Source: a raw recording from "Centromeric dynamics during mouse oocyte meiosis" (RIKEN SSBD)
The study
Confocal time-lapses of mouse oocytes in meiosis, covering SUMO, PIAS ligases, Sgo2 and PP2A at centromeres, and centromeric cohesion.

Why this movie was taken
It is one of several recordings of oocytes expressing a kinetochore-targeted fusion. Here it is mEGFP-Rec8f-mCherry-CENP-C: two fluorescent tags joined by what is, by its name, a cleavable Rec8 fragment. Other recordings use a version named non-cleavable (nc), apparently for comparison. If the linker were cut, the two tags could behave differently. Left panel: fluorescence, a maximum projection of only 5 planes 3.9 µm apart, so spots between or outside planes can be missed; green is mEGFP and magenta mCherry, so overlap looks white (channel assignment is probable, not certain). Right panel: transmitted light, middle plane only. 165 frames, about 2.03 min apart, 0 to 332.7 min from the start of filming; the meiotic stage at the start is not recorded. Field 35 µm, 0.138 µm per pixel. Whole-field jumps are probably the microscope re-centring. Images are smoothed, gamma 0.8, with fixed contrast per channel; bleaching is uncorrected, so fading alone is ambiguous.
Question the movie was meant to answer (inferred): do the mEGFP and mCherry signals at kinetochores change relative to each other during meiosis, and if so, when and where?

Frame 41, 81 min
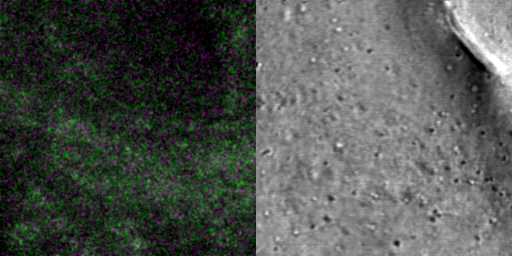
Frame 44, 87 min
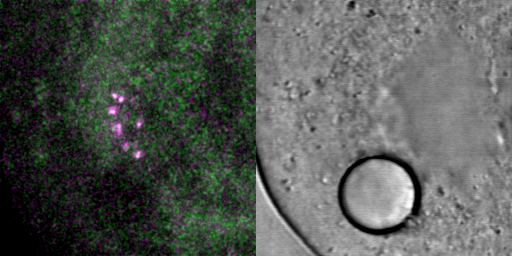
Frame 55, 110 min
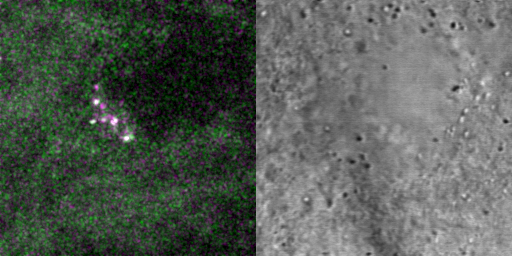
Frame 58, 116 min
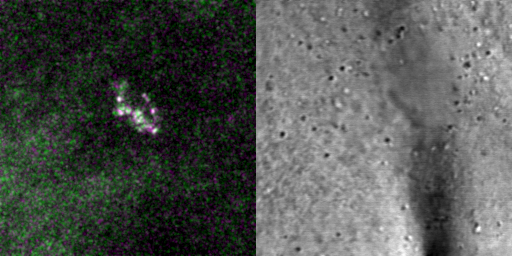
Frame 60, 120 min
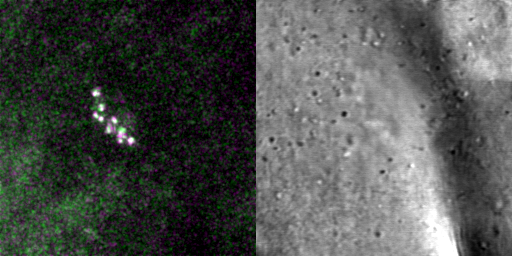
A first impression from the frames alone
Kinetochores regain mEGFP within about 25 min of telophase, before division is visibly complete. Frames: the pooled mEGFP/mCherry ratio sits at about half its starting value at 87-91 min, passes 0.7 at about 101 min and is near its pre-anaphase level by 116 min. At 112 min the partner set also carries mEGFP. Established: a cut linker cannot be rejoined. Inference: intact fusion probably loads or exchanges at CENP-C sites, and its survival implies low separase activity. This would make the sensor report separase shut-off as well as activation, and would imply meiotic kinetochores accept new CENP-C fusion between the two divisions. The background does not predict a recovery. Refocusing during this window limits the exact time course.

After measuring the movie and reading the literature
Kinetochore reporter regains green after anaphase I
In both of the two dividing mouse eggs examined with a cuttable two-colour CENP-C reporter, kinetochores lost the green half at the first division and regained it over about an hour, so intact reporter probably moved in; one dividing egg with an uncuttable version showed no such dip.

What was not tested comes first. No movie measures exchange, translation or separase directly, and only one dividing non-cleavable oocyte was seen. The return of green is observed; its cause is inferred.

The reporter carries mEGFP and mCherry on CENP-C, joined by a Rec8 fragment that separase should cut. Before anaphase I both colours sit on every kinetochore. From 43-45 min the homologues part and green falls: the green/red ratio drops from about 1.1 to 0.27-0.44 by 67-75 min. Both chromosome sets are cut, as separase activation predicts.

Green then returns. The ratio is 0.53-0.64 at 87-91 min, 0.85 at 101 min and 0.96 at 116 min. The brightest spots rise from 0.21 to 0.57 in green while red reads 0.55 and 0.58. At 112 min both sets are green again with the midzone still visible. The reader's times hold, but the '25 min' is the later part of a rise of about 50 min.

A second cleavable oocyte does the same, making 2 of 2 that divided: half recovery near 58 min after onset, 90% near 81 min. The dividing non-cleavable oocyte shows no dip (1 of 1). Two cleavable oocytes that did not divide show none either; the third non-dividing movie, a mutant, says nothing about anaphase.

Several measurements limit this. Red is clipped most during the dip, so its flatness in the main movie is uncertain. In the second oocyte, green doubles at steady red at first, but over the whole recovery spot medians show red falling from 0.40 to 0.26. The ratio later overshoots in the main movie and drifts up in the control. Unclipped spots alone give lows of 0.60 in the control. Sparse planes and maximum projection could distort brightness; they did not produce a ratio below 0.86 in four movies without a dip.

A severed linker cannot rejoin (established). Rising green therefore means intact fusion arrived (inference), and its persistence means cutting had slowed relative to arrival, not stopped. Whether stubs left by exchange, were destroyed, or stayed while more was added is open.

Context makes it less surprising. The nearest paper, PMC12017502, uses the same ratio on histones and reports the drop. A review states separase is inactivated again (PMC9656630). CENP-C is mobile in interphase but not mitosis in DT40 cells (PMC8942963). What I did not find in print is green returning on a CENP-C-anchored sensor between the divisions. The source paper was not available; these movies belong to its Fig. S4A, and it may already show this.

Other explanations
1. Focus, depth, projection or re-centring. For: five planes 3.9 µm apart, maximum projection, refocusing and six empty frames in the window. Against: same course in a second oocyte; no 5-frame mean ratio below 0.86 in the four movies without a dip, against 0.32 and 0.42. About 4%. 
2. Red loss or bleaching raises the ratio. For: uncut oocytes drift from 0.93 to 1.06; late red loss in L12; clipped red in main's dip. Against: green itself rises 2.7-fold (main) and 2-fold (L12). A real contributor to the final part; sole cause about 5%. 
3. Cut stubs are selectively destroyed (an N-degron on Rec8's new end is from memory and unverified) and sites are refilled. Same images as general exchange; not excluded, about 20%. 
4. Net loading without loss of stubs. Predicts red rising with green; not seen, but clipping and focus weaken that. About 20%. 
5. Cytoplasmic haze or bleed-through. Cytoplasmic green/red stays 1.42-1.48 through dip and recovery in main and green returns as spots. About 2%. 
6. Released mEGFP-Rec8 fragment re-binds. No known site; not testable here. About 3%.

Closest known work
Nearest: PMC12017502 (opened passages): H2B-anchored Scc1 and Rec8 separase sensors in mouse oocytes, eGFP/mCherry ratio, cleavage in the last 30 min before polar body extrusion. Same sensor logic and cell; it sits on histones, and the passages read describe the minimum, not a return (I could not see its graphs). Left as new: return of green on a CENP-C-anchored sensor. 
PMC12436617 (opened passages): separase re-inhibition after anaphase I needs cyclin B1-Cdk1, judged by metaphase II spreads. 
PMC9656630 (opened passages): review; a live Scc1 biosensor indicated separase is activated, then inactivated towards meiosis II. It already states the shut-off conclusion. 
PMC8942963 (opened passages): FRAP in chicken DT40 cells, CENP-C mobile in interphase, immobile in mitosis. 
PMC8629431 (opened passages): centromeric Rec8 cleavage in meiosis I; no kinetochore separase sensor in passages found. 
PMC8013787 (opened passages): mScarlet-CenpC as a marker only. 
PMC10721191 (abstract only): dynamic prophase CENP-C in Drosophila oocytes.

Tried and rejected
Sigmoid fit of the main movie: unusable (asymptotes at their bounds, tau 27 min) because of missing frames; threshold crossings used. The 160224_L12 fit gave a midpoint 57.6 min after onset, bootstrap interval 53-63. Unclipped-spot ratio: agrees in main (0.50, 0.83, 1.12) but gives false lows in the non-cleavable oocyte, so I no longer rely on it. Spot-ratio standard deviation: dominated by faint spots. Cytoplasmic ratio: cannot separate cut from uncut mEGFP, and in 160224_L12 it dips to 0.86, as in the non-cleavable movie, probably from depth. Late fall of red per spot is not read as CENP-C loss, since it also occurs in the non-cleavable oocyte. Not run: red photometry free of clipping (the display files are clipped), FRAP, and a second dividing non-cleavable oocyte (movie allowance used).

